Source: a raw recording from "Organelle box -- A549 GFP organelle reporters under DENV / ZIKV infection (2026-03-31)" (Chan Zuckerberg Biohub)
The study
Live human lung adenocarcinoma cells (A549), each well carrying one GFP-tagged organelle marker, were imaged in 3D every 6 h on a spinning-disk confocal. Conditions were Dengue virus, Zika virus and two uninfected replicate wells. The collection pairs organelle markers with label-free images across these conditions; this field was not chosen for what it shows and may be uneventful.

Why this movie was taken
It is one uninfected control field (well B3) for the EEA1 marker. Two grey panels show the same field. Left: GFP-tagged EEA1, a marker for early endosomes, as a maximum projection that may not span the cells' whole depth, shown with gamma 0.7; the brightest parts can saturate. Right: label-free phase, one plane, reconstructed from brightfield. Only 4 frames, at 0, 6, 12 and 18 h after the first frame; no clock is described. Scale 0.352 µm per pixel, so each panel is about 210 µm wide. No virus was added to this well. Display contrast is fixed across the movies of this marker, with no added correction for bleaching, drift or focus. Cells can move, divide or detach unseen between frames, and fields of one well may overlap.

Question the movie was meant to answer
In uninfected cells, do the distribution, number or brightness of the EEA1 signal and the cells' shape, number or arrangement change over 18 h, or stay the same?

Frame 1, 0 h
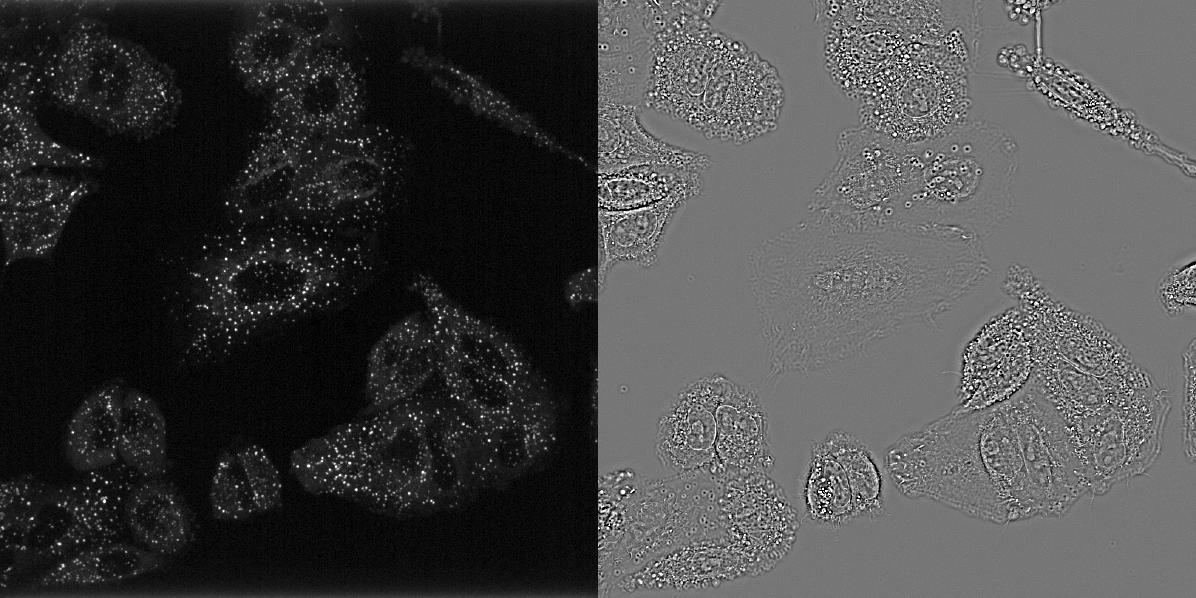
These A549 lung epithelial cells hold a dispersed early endosome compartment, the first sorting station for what they take up, and EEA1 marks it. In work on other cells, EEA1 recognizes Rab5 and the lipid PI3P on early endosomes and tethers incoming vesicles so that they can fuse (PMC7194439); cargo is then recycled to the surface or sent on toward lysosomes, while unbound EEA1 stays in the cytosol. Dengue and Zika viruses enter cells by endocytosis (PMC2592694, PMC7069030), so this virus-free well shows how far the compartment and the cells drift on their own over 18 h.

At the start, nearly every cell carries many separate EEA1 puncta over a faint cytosolic haze, with no large fused clumps. Nuclei exclude the marker; the few puncta over them probably lie above or below in the projection. A large, thinly spread cell near the centre has endosomes gathered around its nucleus and others reaching its periphery, consistent with positioning along microtubules, which are not labelled here. The cells are subconfluent, in small islands with open substrate between them. They range from flat to compact and granular, plus one spindle-shaped cell, and several, the spindle included, have margins studded with small rounded blebs. A cell above the spread one contains rounded vesicles or vacuoles of unknown identity.

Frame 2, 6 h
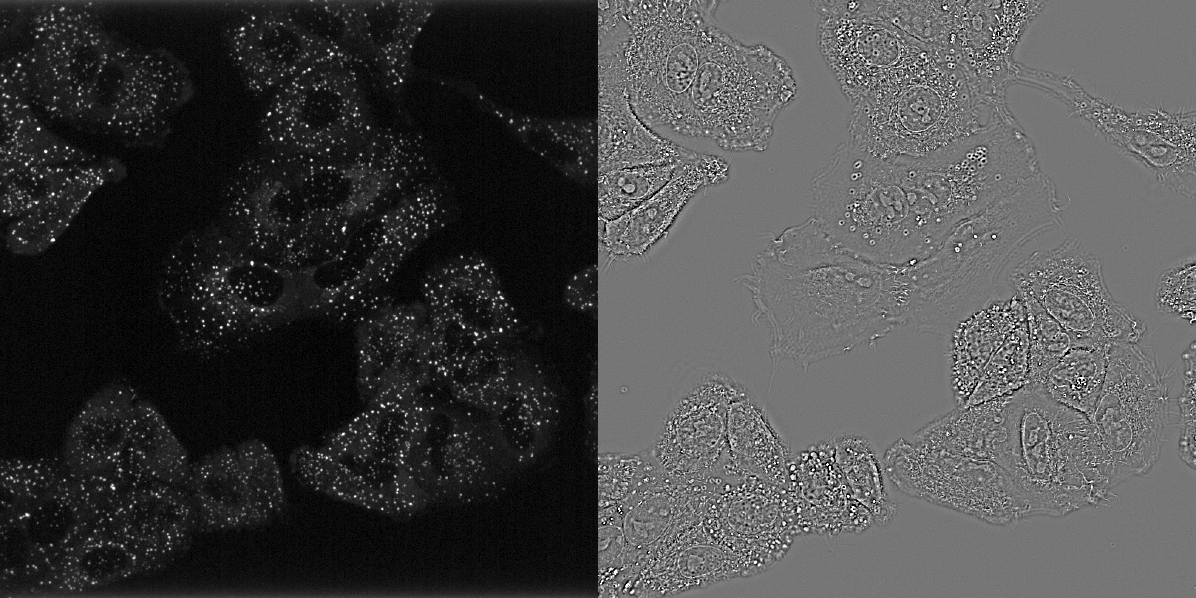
Over these 6 h the cells spread and rearrange, while their early endosomes remain a dispersed population. EEA1 marks separate puncta in nearly every cell, at almost the same density per area of cell (about 60 per 1000 µm²) and brightness as before. This shows a maintained compartment, not a measured rate of uptake: in HeLa cells, blocking endocytosis for 6 h left the number of EEA1 vesicles per cell unchanged (PMC7194439).

The large spread cell's territory now contains two marker-excluding nuclei, with haze and few puncta between them; endosomes lie mostly on their outer sides, toward the free edge in the spread cell. In phase a fringed seam crosses this puncta-poor zone, which favours two adjoining cells over one binucleate cell. They could be daughters of a recent division, or a neighbour may have moved in; no mitosis was caught.

The spindle-shaped cell has lost its blebs, shifted outward and spread, leaving a long, puncta-bearing process toward the upper island, as a migrating cell with a slowly retracting tail would. In the lower right island, a flat cell with bright puncta replaces the narrow protrusion. The compact, granular patch beside it is still compact, and a boundary now crosses it, so it probably holds two cells. The small isolated pair now contacts the lower left island, through movement, spreading or both.

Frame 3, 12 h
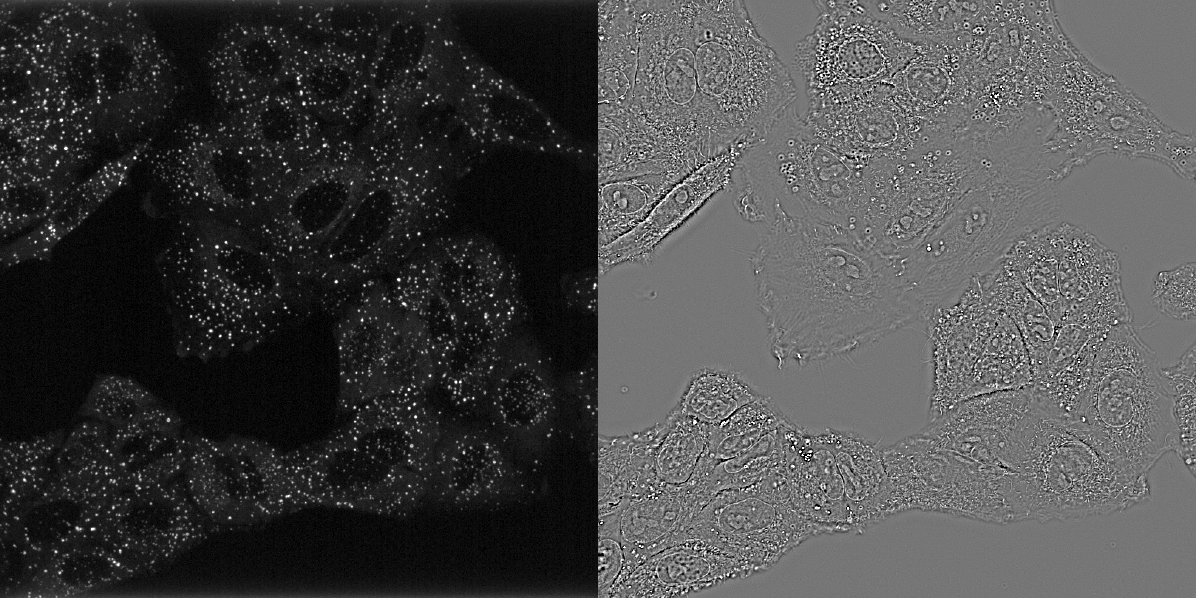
The cells are closing the gaps between islands while keeping their early endosomes dispersed. The two lower islands now share a continuous strip of cells, a thin sheet from the central island has met the tip of the upper left one, and the former spindle-shaped cell has lost its long process and joined the upper island broadly. This fits retraction of the tail, or its being drawn into a shortening cell. The compact, granular patch in the lower right island, compact at both earlier times, has flattened and broadened, still with a boundary inside it; its cells were therefore probably slow to spread rather than dying.

The spread cell's paired nuclei now lie farther apart, each in its own flat territory, with remains of the fringed seam between them, so two separate cells are more likely than one binucleate cell. The vacuolated cell's two nuclei also seem to have separated. The upper island shows an extra nucleus, from division or arrival.

EEA1 remains punctate, with puncta density and brightness across the cells essentially unchanged. The spread cell still holds its endosomes mainly between nucleus and free edge, as at 6 h, perhaps reflecting polarized trafficking.

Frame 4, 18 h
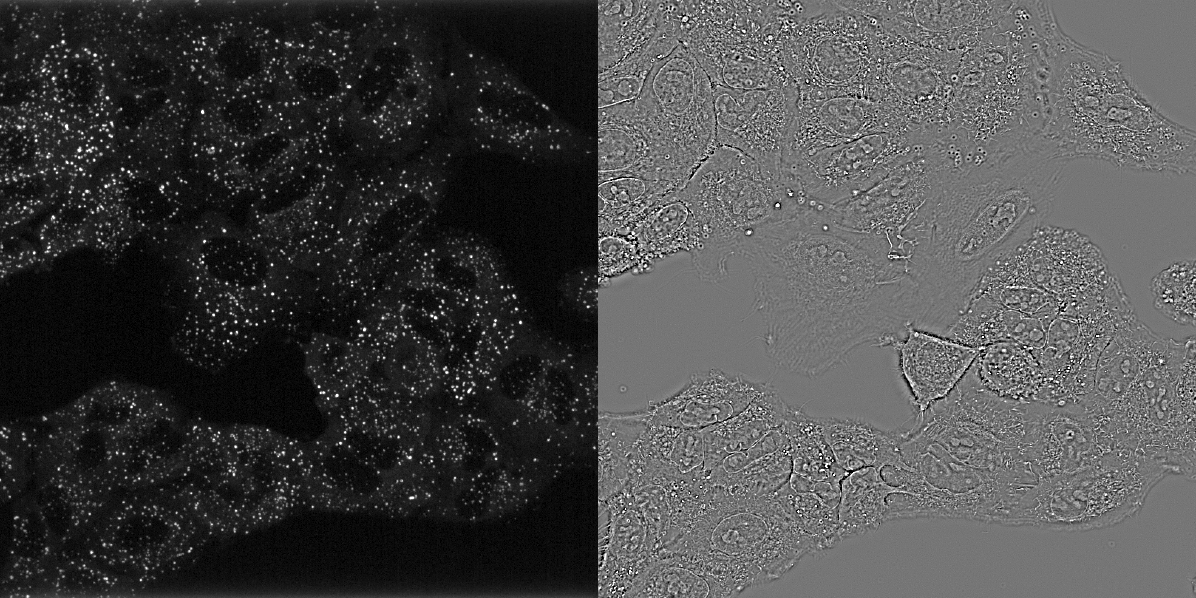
The cells keep packing together while their early endosomes stay dispersed. The upper left and central islands now adjoin along a broad front where a gap had remained. Migration, spreading and probably some division could all contribute; no mitosis was caught. The candidate for division is the former small pair in the lower strip: where two nuclei lay side by side at 12 h, several smaller nuclear outlines are now crowded together between tight clefts, though lobed nuclei or arriving neighbours could look alike.

Contact is not one-way. A marker-poor seam now separates the former spindle-shaped cell from the dense part of the upper island, so their margins have thinned or drawn apart there.

The spread cell still holds its endosomes mainly between nucleus and free edge, an asymmetry present at each time since 6 h, as expected of stable polarity, although the nucleus lying off-centre could also produce it.

On the lower right island's inner flank, the two-part patch has become an angular, sharp-edged cell, its corner reaching the spread cell's margin, beside a rounded, granular one. Contraction against neighbours would fit; EEA1 puncta persist in both.

The upper left cells carry more puncta per area (about 98 per 1000 µm², against 67 at 0 h), slightly brighter, perhaps because crowding thickens cells in projection. Elsewhere density stays near 60, so the record shows substantial cell rearrangement around a broadly stable early endosome population.

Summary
These A549 cells keep a distributed early endosome system while growing into a more continuous sheet. In other work, EEA1 recognizes Rab5 and PI3P on early endosomes and tethers incoming vesicles for fusion (PMC7194439), before cargo is recycled or sent toward lysosomes; unbound EEA1 stays in the cytosol. Here nearly every cell shows separate puncta over cytosolic haze at all four times.

At 0 h the cells form separate islands, several with blebbed margins. By 6 h a spindle-shaped cell has moved and spread, leaving a long process, and a second nucleus lies in the spread cell's territory, across a fringed seam that favours two cells. By 12 h the process is gone, the lower islands have joined, a compact patch has flattened, and the paired nuclei are farther apart. By 18 h the upper left and central islands adjoin broadly, more nuclei occupy the field, and crowded small nuclear outlines in the lower strip suggest division. Migration, spreading and probably division drive this; no mitosis was caught here, though rounded, mitotic-looking cells appear in other uninfected fields. From 6 to 18 h, one spread cell keeps its endosomes mainly toward its free edge.

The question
The movie answers partly. The arrangement of the cells clearly changes: cell cover rises from about half to nearly three quarters of the field, islands merge, shapes shift, and more nuclei are present at 12 and 18 h than at 0 h, from division, arrival or both. EEA1 stays punctate and dispersed. Detected puncta rise from about 1350 to 2100, nearly in step with cover: their density goes from 60 to 65 per 1000 µm² of cell and their typical brightness changes by less than about 10%. Number per cell was not measured. Most of the small rise is local: upper left cells go from 67 to 98 puncta per 1000 µm², while the rest stay near 60. Other uninfected fields drift by as much or more in density, so this is within control variation. A stable compartment does not show stable uptake, since EEA1 vesicle number in HeLa cells did not change when endocytosis was blocked (PMC7194439). Six-hour gaps, some saturation and a projection of uncertain depth leave smaller changes unresolved.

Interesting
1. The spread cell's endosomes surround its nucleus at 0 h but lie mainly toward its free edge from 6 h on, when a second cell adjoins its other side. Contact with a neighbour may polarize trafficking, the arrangement may follow a division, or the nucleus may simply have moved off-centre. Confidence is moderate for the pattern, low for the cause. Image every few minutes with microtubule and centrosome markers, and open new free edges by scratching.

2. Neighbouring cells differ in EEA1: the small isolated pair at 0 h has puncta roughly 30% dimmer than the spread cell. Reporter level, cell cycle stage or thickness could explain this. Confidence is moderate. Measure puncta through full-depth stacks alongside endogenous EEA1 staining and a cell-cycle reporter.

3. Rounded vesicles persist in the vacuolated cell's territory from 0 to 12 h, and some remain nearby at 18 h, without obvious EEA1 rims. They could be lipid droplets, macropinosomes, late endosomes or lamellar body-like organelles. Confidence in their identity is low. Test with neutral-lipid dye, dextran uptake and LAMP1.

